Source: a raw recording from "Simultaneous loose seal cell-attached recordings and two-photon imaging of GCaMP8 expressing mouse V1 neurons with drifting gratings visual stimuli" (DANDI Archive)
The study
The authors tested jGCaMP8 calcium sensors in layer 2/3 of mouse primary visual cortex, combining two-photon imaging with loose-seal, cell-attached recording of one neuron, to ask how quickly and sensitively each sensor's fluorescence reports action potentials.

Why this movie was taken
It is one of many recordings across sensors and cells, so it may be uneventful. Lightly anaesthetised male mouse, AAV-expressed jGCaMP8f (brighter when calcium rises) in cell bodies and neuropil, logged depth 102 µm. The recorded pyramidal neuron is about 23% from left, 46% from top of each panel. Top: fluorescence, fixed contrast, gamma 0.7. Bottom: same field, smoothed dF/F against each pixel's 25th percentile, black -10.7% to white +168.3%. Pixels 0.39 µm. Imaged at 122 Hz, 30 raw frames averaged per frame (about 0.25 s), so faster changes are blurred; motion-corrected by the authors, no bleaching correction stated. Clip 0 to 59.53 s. Full-field gratings (1 Hz) drift for 2 s every 4 s, from 1.7 s; directions in order: 270, 270, 135, 90, 180, 90, 45, 315, 0, 270, 0, 315, 135, 135, 315°. Pipette-detected spikes (approximate): 13.8, 15.0 (3), 31.0, 46.5, 48.8, 50.5 (5), 57.5 s.

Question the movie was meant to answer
Does fluorescence in the recorded neuron, other cells or neuropil change with the gratings or the recorded spikes, and if so when and where?

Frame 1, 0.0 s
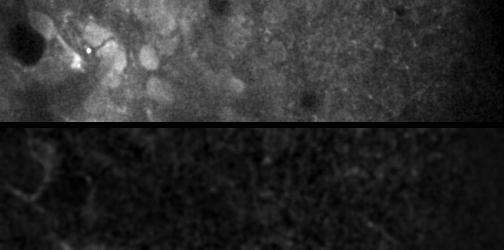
Layer 2/3 of visual cortex packs pyramidal cell bodies, probably with some interneurons, into a mesh of dendrites, axons and blood vessels. When a neuron here spikes, voltage-gated channels admit calcium, which binds the calmodulin part of jGCaMP8f and brightens it until pumps and buffers clear the ion. Pyramidal cells in mouse V1 are often orientation-tuned and fire sparsely, especially under anaesthesia, so each grating should recruit only some cells. Neuropil pools calcium signals from many fine processes and can respond more broadly. The attached pipette reports one neuron's spikes, testing whether a single spike's brief signal survives 0.25 s averaging.

At this moment, before the first grating and with no recorded spike, the tissue is near baseline. The recorded neuron sits among a cluster of well-labelled somata, yet it shows no clear dF/F rise, so its resting brightness reflects indicator level and baseline calcium rather than firing. The dark round gaps are probably vessels, which lack indicator. Weak dF/F outlines the largest gap and the cell body beside it, and a faint thread crosses the neuropil farther away. These could be modest calcium in processes, but signal along a sharp vessel edge could equally be residual tissue movement.

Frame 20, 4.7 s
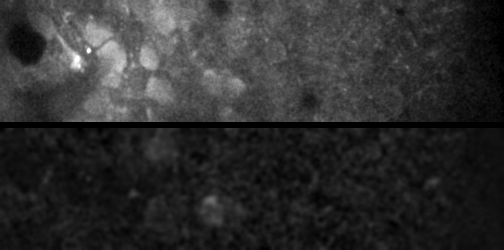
The neuropil answers the first 270° grating (1.7 to 3.7 s) weakly, while individual cells and fine structures brighten at their own times. Neuropil dF/F lies about 2 to 4% below zero just before onset, reaches about 9% at 2.5 s, stays near 4 to 5% for the rest of the drift and returns to baseline by 4.4 s. This probably pools visual input to many thin processes; in other V1 recordings, neuropil follows gratings more reliably than nearby somata, especially under anaesthesia (PMC5519560). A lone punctum about 3 µm across peaks at 1.2 s, fades during the drift and brightens again from 3.9 s, just after it stops. It may be a dendritic segment or bouton that fires spontaneously, or one that is quieter while the grating moves.

At 4.7 s, about 1 s after the grating ended, a soma that was barely distinguishable from the neuropil brightens beside a labelled neighbour, probably from a few spontaneous or offset-evoked spikes. A blurred soma nearer the main cluster has been rising since about 3.9 s. The recorded neuron stays flat, matching its silent pipette. The vessel-edge outline is gone by 0.7 s, which favours tissue movement over calcium there.

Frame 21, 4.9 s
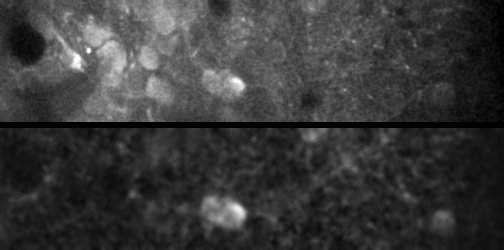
Several neurons far apart now raise calcium within the same quarter second, in the blank period about 1.2 s after the first grating ended and 0.8 s before the next. The soma that began rising at 4.7 s climbs further, and its labelled neighbour overtakes it (about 110% against 75%), with the strongest signal in a crescent along one side, probably cytoplasm around an indicator-poor nucleus. A dim soma far out in the neuropil and another at the field's edge also light up, and the neuropil between them jumps to about 17%, including a few thread-like processes.

This looks like shared, spontaneous network drive, perhaps an anaesthesia-related up-state that brings a few cells to fire bursts, although a late offset response is possible. The recorded neuron and most of its well-labelled cluster stay flat, so recruitment is sparse, consistent with the silent pipette.

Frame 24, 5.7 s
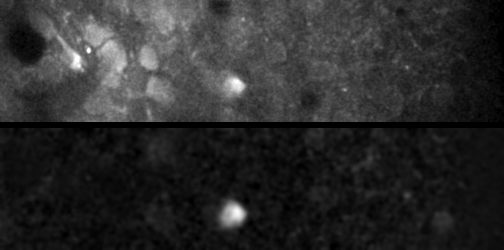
The shared burst is ending, and one neuron outlasts the others. The soma that rose first is still high at 5.2 s, halves by 5.4 s and is near baseline by 5.7 s. Its labelled neighbour instead climbs to about 160% dF/F at 5.2 and 5.4 s, then starts to fall at 5.7 s. jGCaMP8f is fast after single spikes, so this sustained peak probably reflects a longer spike train. The sensor itself also contributes, because in brain slices its decay slowed about threefold after ten spikes compared with one (PMC12045362).

At 5.4 s a short stub and a thin thread extend from this soma, probably a dendrite or axon sharing its calcium rise. The neuropil peaks at about 21% at 5.2 s, and both it and the edge soma have largely fallen by 5.7 s. The dim distant soma holds its rise to 5.4 s and is still half raised at 5.7 s. The recorded neuron remains flat, matching its silent pipette.

The second 270° grating begins only around 5.7 s, so it cannot have caused this burst, and any response to it is not yet distinguishable.

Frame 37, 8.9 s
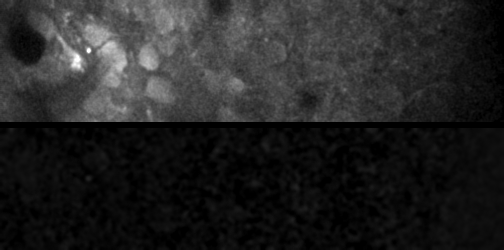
The neuron that kept firing after the shared burst now falls silent and clears its calcium. Its dF/F drops from about 120% at 5.7 s to 50% at 6.1 s, is faint at 6.6 s and under 10% by 7.4 s; the dim distant soma is already near baseline by 6.1 s. The faint tail probably reflects slower clearance of a large calcium load, slow sensor states filled by the burst, or a few last spikes.

This decline runs through the second 270° grating (about 5.7 to 7.7 s), so the stimulus does not sustain the cell, and no other soma clearly responds. Thin processes in the neuropil far from the labelled cluster do brighten weakly: a hooked thread stands out at 6.6 s, with fragments lasting to 7.9 s. They may be active axons or dendrites with visual input, but similar threads lit before this grating, so the link is weak.

At 8.9 s the tissue is quiet in an unchanged focal plane, so the cells' dimming is calcium clearance rather than loss of focus. The recorded neuron remains flat, matching its silent pipette.

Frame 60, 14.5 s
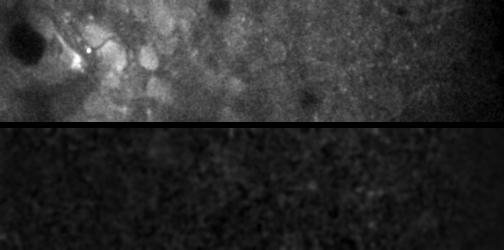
Two separated neurons fire together just before the third grating (135°, from about 9.7 s). At 9.3 s a cell far out in the neuropil and the labelled soma adjoining the recorded neuron rise within the same quarter second; the distant cell is already at its peak, and the labelled one reaches about 50% at 9.6 s. Because both rises begin before the stimulus, they must be spontaneous, or a late aftermath of the previous trial, rather than driven by this grating. The distant cell is back at baseline by 10.8 s. The labelled neighbour falls by half at once but stays 10% raised to about 12 s, perhaps from a few later spikes or slow clearance in a soma whose indicator fills the nucleus.

Another soma between them lights at 13.5 s, just before the 90° grating, so it too is probably spontaneous; it is quiet at 14.5 s. The small distant punctum brightens at 12.0 s, again in a blank. During the 135° grating no soma starts a clear response, and the far neuropil shows only weak scattered puncta.

The recorded neuron shows nothing separable from noise in any view after its single spike at 13.8 s, so one spike's brief signal does not survive quarter-second averaging here.

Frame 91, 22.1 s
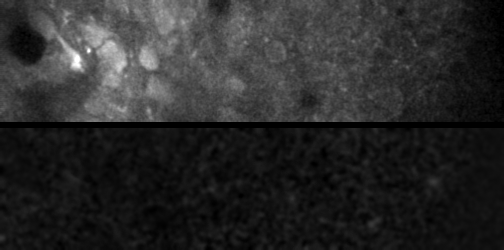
A compact structure in the far neuropil takes up a large calcium load while the rest of the tissue stays quiet. It is at baseline at 19.7 s, rises at 19.9 s, within about 0.3 s of the 180° grating stopping, reaches about 120% at 20.4 to 20.7 s, peaks a second time at 21.4 s and is nearly gone by 22.1 s. It occupies the same place as the lone punctum of the first seconds and is only about 3 µm across, so it is probably a dendritic segment, a bouton or a process crossing the plane rather than a soma. Its two peaks over 2 s suggest repeated activation. The start just after drift ends fits an offset response or release from suppression by the grating, though spontaneous activity remains possible. No soma joins in.

Earlier, at 16.0 s, 0.3 s after the 90° grating ended, the indistinct soma and the margin of its labelled neighbour brighten briefly together. During the 180° grating that labelled soma rises only faintly, near 18 s.

The recorded neuron's three spikes at 15.0 s coincide with a rise of about 5% in one view, too close to noise to call a response. At 22.1 s, about 0.4 s into the 90° grating, there is no population response.

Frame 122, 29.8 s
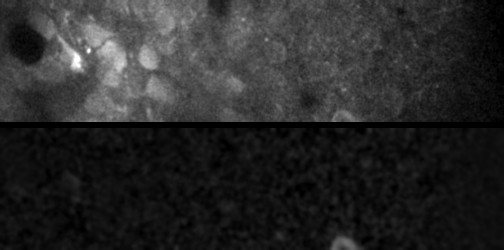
Two abutting neurons at one patch of distant neuropil fire a quarter second apart, and one of them fires again later. At 24.6 s, about 0.9 s after the 90° grating ended, a soma brightens to about 90% together with a tapering process, probably a pyramidal cell and its dendrite. At 24.8 s its neighbour rises to nearly 100% as the first already falls; both are low by 26.1 s. At 29.8 s the neighbour lights again as a ring, its cytoplasm bright around an indicator-poor nucleus. The 315° grating began only about 0.1 s earlier, so spontaneous firing is at least as likely as visual drive.

A blurred soma beside the main cluster behaves differently. It rises to about 30% at 22.9 s, during the 90° grating, and stays raised, with a second peak at 25.3 s, until about 26 s. Sustained drive that outlasts the stimulus is plausible, but its position slightly out of focus limits the reading. The compact distant structure brightens at 23.9 s, just after drift stops, and again at 25.6 s.

Neuropil rises to about 9% late in the 90° grating (23.4 s), probably pooled visual input, but a similar diffuse rise at 28.5 s follows the 45° grating by about 0.8 s. The recorded neuron remains flat, matching its silent pipette.

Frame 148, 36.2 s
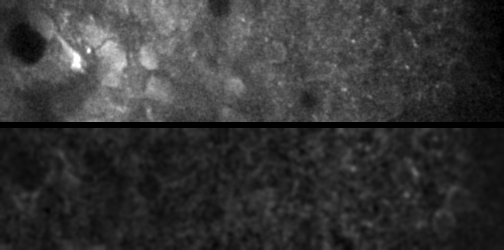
Fine processes across the neuropil now share a broad, moderate calcium rise, the most widespread since the 4.9 s burst but carried by neurites rather than strongly firing somata. The neuropil is quiet at 33.0 and 33.9 s, lifts to about 8% late in the 0° grating (33.7 to 35.7 s), dips to baseline as the drift stops, then climbs from 35.9 s to about 16% at 36.2 s. This second, larger rise starts about 0.2 s after the end of the stimulus, so an offset response or spontaneous network drive fits better than drive by the moving grating. The dim distant soma that joined the 4.9 s burst shows again as a faint ring, so part of the same group is probably recruited. The focal plane is unchanged, which supports calcium rather than movement as the cause.

Earlier, at 30.0 s, a second distant soma rises to about 40%, 0.3 s into the 315° grating and a quarter second after the ring-shaped soma. Both fade while that grating still drifts, so the stimulus may have triggered but did not sustain them.

The recorded neuron stays flat against the brighter neuropil. After its single spike at 31.0 s its soma rises by only about 3%, no more than noise and matched in part by an adjacent silent-looking cell.

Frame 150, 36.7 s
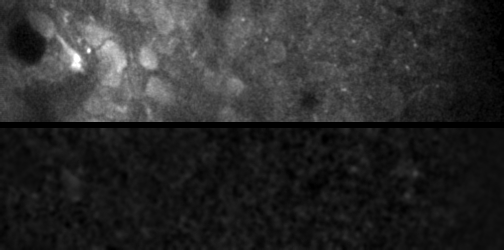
The shared calcium rise ends abruptly in the blank period after the 0° grating, about 1 s after drift stopped and 1 s before the next stimulus. Neuropil is still at about 13% at 36.4 s, then falls to 2% by 36.7 s. A fall within about a quarter second fits jGCaMP8f's fast decay once synchronous input stops, and no change in tissue position or focus accompanies it.

Activity also passes between cells as the event ends. The ring-shaped soma seen at 36.2 s fades by 36.4 s, while another nearby lights around an indicator-poor nucleus, then nearly vanishes by 36.7 s. The short thread bright at 36.2 s lies along this second soma's margin, so it may be the cell's cytoplasm or an adjoining neurite. Staggered brief firing within spontaneous network drive is plausible, though an offset response remains possible. The recorded neuron stays flat, matching its silent pipette.

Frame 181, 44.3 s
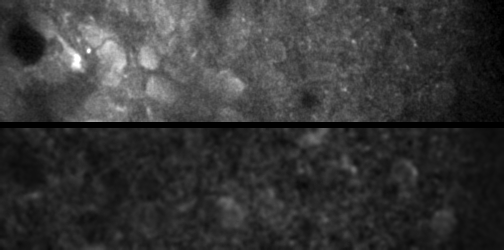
Several scattered neurons and the surrounding neuropil raise calcium together, starting at 44.0 s, about 0.3 s after the second 0° grating stopped, and clear by 44.3 s. The moderately labelled soma between the main cluster and the far neuropil brightens, as do a soma at the field's edge and two distant cells. These are largely the same cells as before: the moderately labelled soma is the one active longest after the 4.9 s burst, the edge soma and one distant soma joined that burst too, and the other distant cell lit at 36.4 s. A recurring group, released soon after both 0° gratings, makes an offset response to that direction more plausible, but two trials cannot exclude spontaneous network drive.

Visual drive is clearer in the preceding 270° trial (37.7 to 39.7 s). Neuropil climbs from baseline to about 12% at 38.6 s, with bright threads, and falls late in the drift. A soma at the field's edge near the recorded neuron reaches about 70% at 38.9 s, 1.2 s into that grating. The distant punctum lights at 37.6 s, just before the drift.

The recorded neuron stays flat through the shared event, matching its silent pipette and showing that recruitment is selective.

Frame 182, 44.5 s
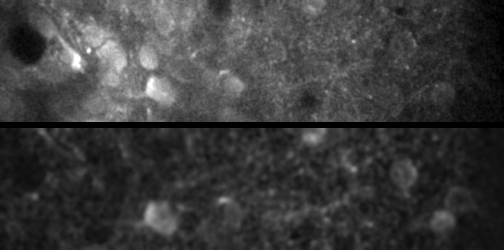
The shared event now draws in a strongly labelled neuron of the main cluster. Raised only about 14% at 44.3 s, its soma reaches nearly 70% within a quarter second, probably from a spike burst. Signal is strongest along one side, and a thin process leaving the soma brightens with it, probably a dendrite or axon. This is a different cell from the one active longest after the 4.9 s burst; that neuron lies about 28 µm away and is itself moderately raised now. The strongly labelled cell rose only weakly in the 4.9 s event, so its share in network events varies.

Recruitment is staggered: the edge soma and two distant cells rise further and a third faint ring appears beside them, while the moderately labelled soma holds near 40% with a bright spot at its margin. Long threads also light in the distant neuropil, which reaches about 20%. The tissue has not moved, so these thin outlines are probably active processes.

At about 0.8 s after the 0° grating, spontaneous network drive or a delayed response both remain possible. The recorded neuron stays flat, matching its silent pipette.

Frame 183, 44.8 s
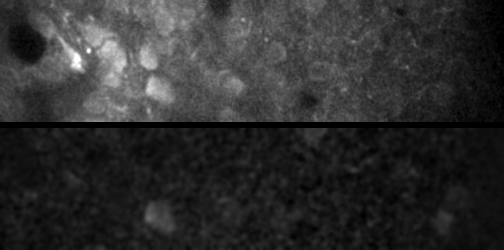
The shared calcium event collapses within a quarter second, about 1.1 s after the 0° grating stopped and 0.9 s before the next stimulus. Neuropil drops from about 20% to 5%, and the distant ring-shaped soma and the long threads fall close to baseline, while the edge soma and one far soma keep about 20 to 25%. The labelled cluster neuron, the last to join, loses nearly half its signal and its process goes dark, yet it remains the most raised cell, as expected if it fired latest or took up the largest calcium load.

Most cells probably stopped spiking together as shared excitation ended, letting pumps and buffers clear calcium. The tissue keeps its position and focus, so the drop is physiological. The first 0° trial ended equally abruptly at a similar delay, which strengthens a delayed or offset response to this direction, but spontaneous network drive remains possible. The recorded neuron stays flat, matching its silent pipette.

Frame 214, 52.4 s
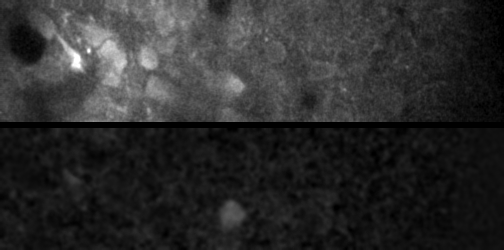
Individual neurons now fire in turn, and the recorded neuron gives its one readable response. Its five-spike burst at 50.5 s, during the 135° grating, raises its soma by about 11 to 13% at 50.4 and 50.7 s, with a trace at 50.9 s and none by 51.2 s, while an adjacent labelled soma hardly changes. Several closely spaced spikes thus survive quarter-second averaging, whereas its single spikes at 46.5 and 48.8 s leave no clear mark. At 49.0 to 49.2 s only a cap at the upper margin of this soma brightens; the body stays flat, so the cap may belong to an adjoining cell or process.

The moderately labelled soma fires twice during gratings: it peaks above 110% at 46.5 s, about 0.8 s into 315°, with a ring-shaped distant soma, and above 140% at 51.6 s, after starting to rise 1.7 s into 135°. At 52.4 s it is clearing calcium, down to about 45%. Visual drive is possible, but most other trials did not excite it.

Between times, a soma at the field's edge reaches 90% at 45.0 s as the shared event ends. The compact distant structure brightens at 48.0 s, just after the 315° grating stops, and an indistinct soma follows at 48.7 s.

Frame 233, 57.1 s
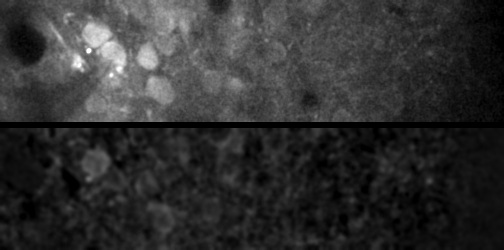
The moderately labelled soma finishes clearing the burst that began in the previous 135° grating, falling to about 25% by 53.1 s and near baseline by 53.9 s. It stays quiet through the repeated 135° grating (53.7 to 55.7 s), so its earlier response to that direction is not reliable.

Other cells take turns. At 53.4 s, before the grating, the cap at the recorded neuron's upper margin brightens with no pipette spike, which supports its belonging to another cell or process. The distant ring-shaped soma at the field's edge rises from 55.1 s to nearly 60% at 55.3 s, late in the drift, and fades by 56.1 s. In the blank, the strongly labelled cluster soma rises modestly at 56.3 s. At 56.6 s the recorded neuron's labelled neighbour leaps to about 60% across its whole soma, process included, within one quarter second, as expected of a spike burst.

From about 56.8 s the plane shifts: the neighbour stays at 40 to 45%, several cluster somata sharpen together, and the bright process near the vessel dims below its baseline. Persistent changes after that cannot be read as calcium alone, including a slow rise in the recorded neuron, whose pipette is silent.

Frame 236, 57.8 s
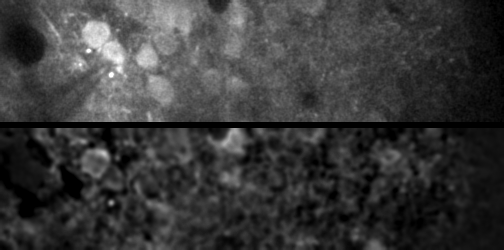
The tissue is most likely still moving through the imaging plane, and this movement outweighs any clear calcium event. From 57.1 to 57.8 s, signal builds steadily in a crescent hugging the small vessel and around the rim of the recorded neuron's labelled neighbour, while tissue beside the large vessel falls below baseline. These opposite changes follow structural edges, and several cell outlines change together, as expected if the plane slides to a new level; synchronous firing would not darken the vessel surround. A faint ring in the distant neuropil and a patch below the small vessel also rise, and could be cells with real calcium, but this cannot be separated from the shift.

The ramp begins before the final 315° grating (about 57.7 s), so the stimulus did not start it. The recorded neuron's spike at about 57.5 s is covered by these views, yet its soma shows only a slight, persistent rise and a changing outline, with no distinct transient. A single-spike response could be hidden by averaging and movement.

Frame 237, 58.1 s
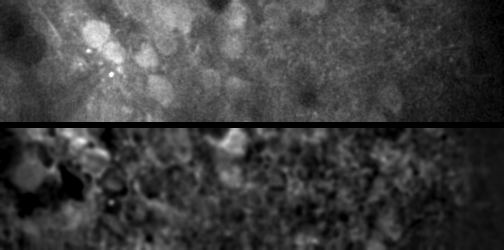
The tissue moves further and faster, and displacement, not firing, dominates this quarter second. The clearest evidence is the large vessel: its lumen should contain no indicator, yet part of it rises well above its own baseline as its dark profile shifts and becomes less sharp in the raw fluorescence. Neighbouring tissue stays below baseline, while patches above the recorded neuron's labelled neighbour and beside the small vessel brighten. That neighbour's rim becomes a lopsided crescent, as expected when a cell edge slides across the plane. Breathing, a body movement or vessel dilation could be responsible, but the frames do not identify which.

The final 315° grating has been drifting for about 0.4 s, so some patchy neuropil signal could be visual input, and a faint soma emerging in the distant neuropil could be active. Neither can be separated from the new focus. The recorded neuron's edge darkens around a weak centre, giving no readable response to its 57.5 s spike.

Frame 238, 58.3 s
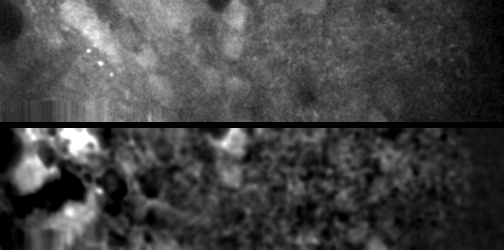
The tissue around the recorded neuron is now thrown sideways as well as in depth, so this interval shows mechanical movement rather than a population calcium event. The large vessel's dark profile jumps about 12 µm toward the field's edge, tissue fills where its lumen had been, and dF/F there rises steeply. The recorded neuron and its labelled neighbour smear into one streak running in the same direction, as expected if they travelled more than a cell body's width while the raw frames were averaged. Tissue they leave falls below baseline and tissue they cover saturates.

The distant neuropil and its small dark vessel move sideways by well under 1 µm, so the lateral jump is local. The fine pattern of that neuropil has nevertheless lost about half its match to its resting pattern, far more than in any earlier calcium event, so the change of depth probably extends across the whole field. Local strain, perhaps from the pipette or a body movement, is plausible for the jump, although uneven motion correction could distort its extent; streaked filling at the lower edge shows correction is failing there.

The distant neuropil shows no separable response to the 315° grating. The recorded neuron's 57.5 s spike remains unreadable.

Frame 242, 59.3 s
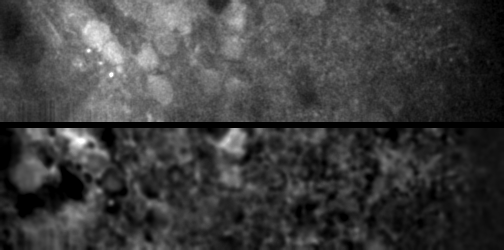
The displaced tissue springs back toward its resting position, so this interval shows mechanical recovery rather than calcium clearance. The recorded neuron and its labelled neighbour stay smeared through 58.8 s, begin to reappear at 59.0 s and are largely back in place by 59.3 s, while nearby cells sharpen with them. Three bright puncta lie along the direction of movement. By 59.3 s the outer two stand where bright puncta stood before the jump, so they are separate objects; the middle one appears only during the displacement and is probably a shifted image of one of them.

The vessel's dark lumen spreads back, and the false dF/F rise there drops by roughly half. Recovery is incomplete, because the lumen and displaced edges remain abnormal. The crescent beside the small vessel also persists, suggesting a focus change that outlasts the sideways jump, though sustained calcium there cannot be excluded.

With the final 315° grating still drifting, distant neuropil shows only faint threads and no clear response. The recorded neuron, silent since 57.5 s, shows no distinct transient; any brief signal from that spike would probably have decayed by now.

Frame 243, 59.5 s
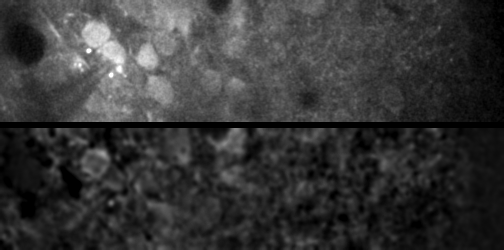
The sideways displacement has now reversed, and the strongest false activity goes with it. The large vessel regains a sharp, dark lumen, the dF/F rise there disappears, and the recorded neuron and its neighbour are again two crisp somata. Calcium clearance could not restore anatomy, so the jump was mechanical and reversible. The change of depth is not: tissue structure matches its pre-movement pattern no better than at about 57.5 s, before the jump. A patch between the vessel and the recorded neuron, where a bright process used to lie, stays below baseline. The crescent beside the small vessel fades by nearly half but remains raised.

The neighbour keeps a ring-shaped rise of about 40 to 45%, at the level it has held since the plane began to shift. A new depth through the soma probably explains most of this, although continuing calcium in cytoplasm around an indicator-poor nucleus cannot be excluded. The 315° grating is still drifting, yet other somata and distant neuropil show no clear response. The recorded neuron shows no transient, consistent with its silent pipette.

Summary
Layer 2/3 neurons convert spike-driven calcium entry into jGCaMP8f brightness, which fades once firing stops and pumps and buffers clear the ion. Here a mostly quiet network produced sparse, brief activity over a weak neuropil response to the gratings. Several separated neurons rose together at 4.9 s, and one labelled cell stayed near its peak to 5.4 s before clearing by 7.4 s. Isolated cells then fired at different times, including 9.3 to 9.6, 13.5, 24.6 to 24.8, 29.8 and 38.9 s, and a compact distant structure from 19.9 s. Fine processes shared a broad rise at 36.2 s that collapsed by 36.7 s. A second multicellular event began at 44.0 s, drew in a strongly labelled neuron at 44.5 s and had largely collapsed by 44.8 s. The cell active longest in the first event fired again at 46.5 and 51.6 s, during gratings. The recorded neuron brightened by about 12% with its five-spike burst at 50.5 s. From about 56.8 s the focal plane shifted, and a local sideways jump of about 12 µm peaked between 58.3 and 59.0 s. The jump had reversed by 59.5 s but the focus had not, so late dF/F changes are mainly mechanical.

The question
Largely yes. The recorded neuron brightened with its five spikes at 50.5 s, across its soma and for about half a second. Its three spikes at 15.0 s gave at most 5% in one view, and its single spikes gave nothing separable from noise. That limit comes at least partly from quarter-second averaging, so it is not evidence of sensor failure; movement hides the 57.5 s spike. Neuropil rose during the gratings by about 3 to 4% on average, within half a second of onset, and fell back late in the blanks; this excludes the shared events and was positive in 9 of 12 usable trials, though the largest neuropil rises came in blanks. In other work neuropil also follows gratings more reliably than somata (PMC5519560). Somata were less consistent: some fired during drift (29.8, 30.0, 38.9, 46.5, 51.6 and 55.3 s), but none did so on every repeat of a direction. The large shared events all fell in blanks. The rises beginning about 0.2 to 0.3 s after both 0° trials suggest an offset response, but two trials cannot exclude spontaneous network drive.

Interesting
1. One distant structure about 3 µm across began every clear rise, ten in all, during blanks, six of them within 0.7 s of drift ending. It may be a process suppressed by gratings or excited at their offset. Confidence is low to moderate, because it was picked after viewing and did not respond after every grating. Random blank durations and stimulus-free trials would test it.

2. The shared events reused cells. The moderately labelled soma, an edge soma and a distant soma joined both the 4.9 and 44.3 s events, and another distant soma lit at 36.4 and 44.5 s. The strongly labelled cluster neuron rose strongly only in the last. A recurring local ensemble, as described in awake V1 (PMC8376248), is plausible. Confidence is moderate for cell identity and low for cause. Longer recordings with local field potential would test it.

3. Five spikes raised the recorded neuron by only about 12%, while other cells reached 50 to 160% with unknown spike counts. Averaging explains part of this. Nuclear filling by the indicator, linked elsewhere to weaker responses (PMC9699699), might add to it, but its bright neighbour reached nearly 60%. Confidence is low. Full-rate traces, z-stacks and paired recordings would separate these.

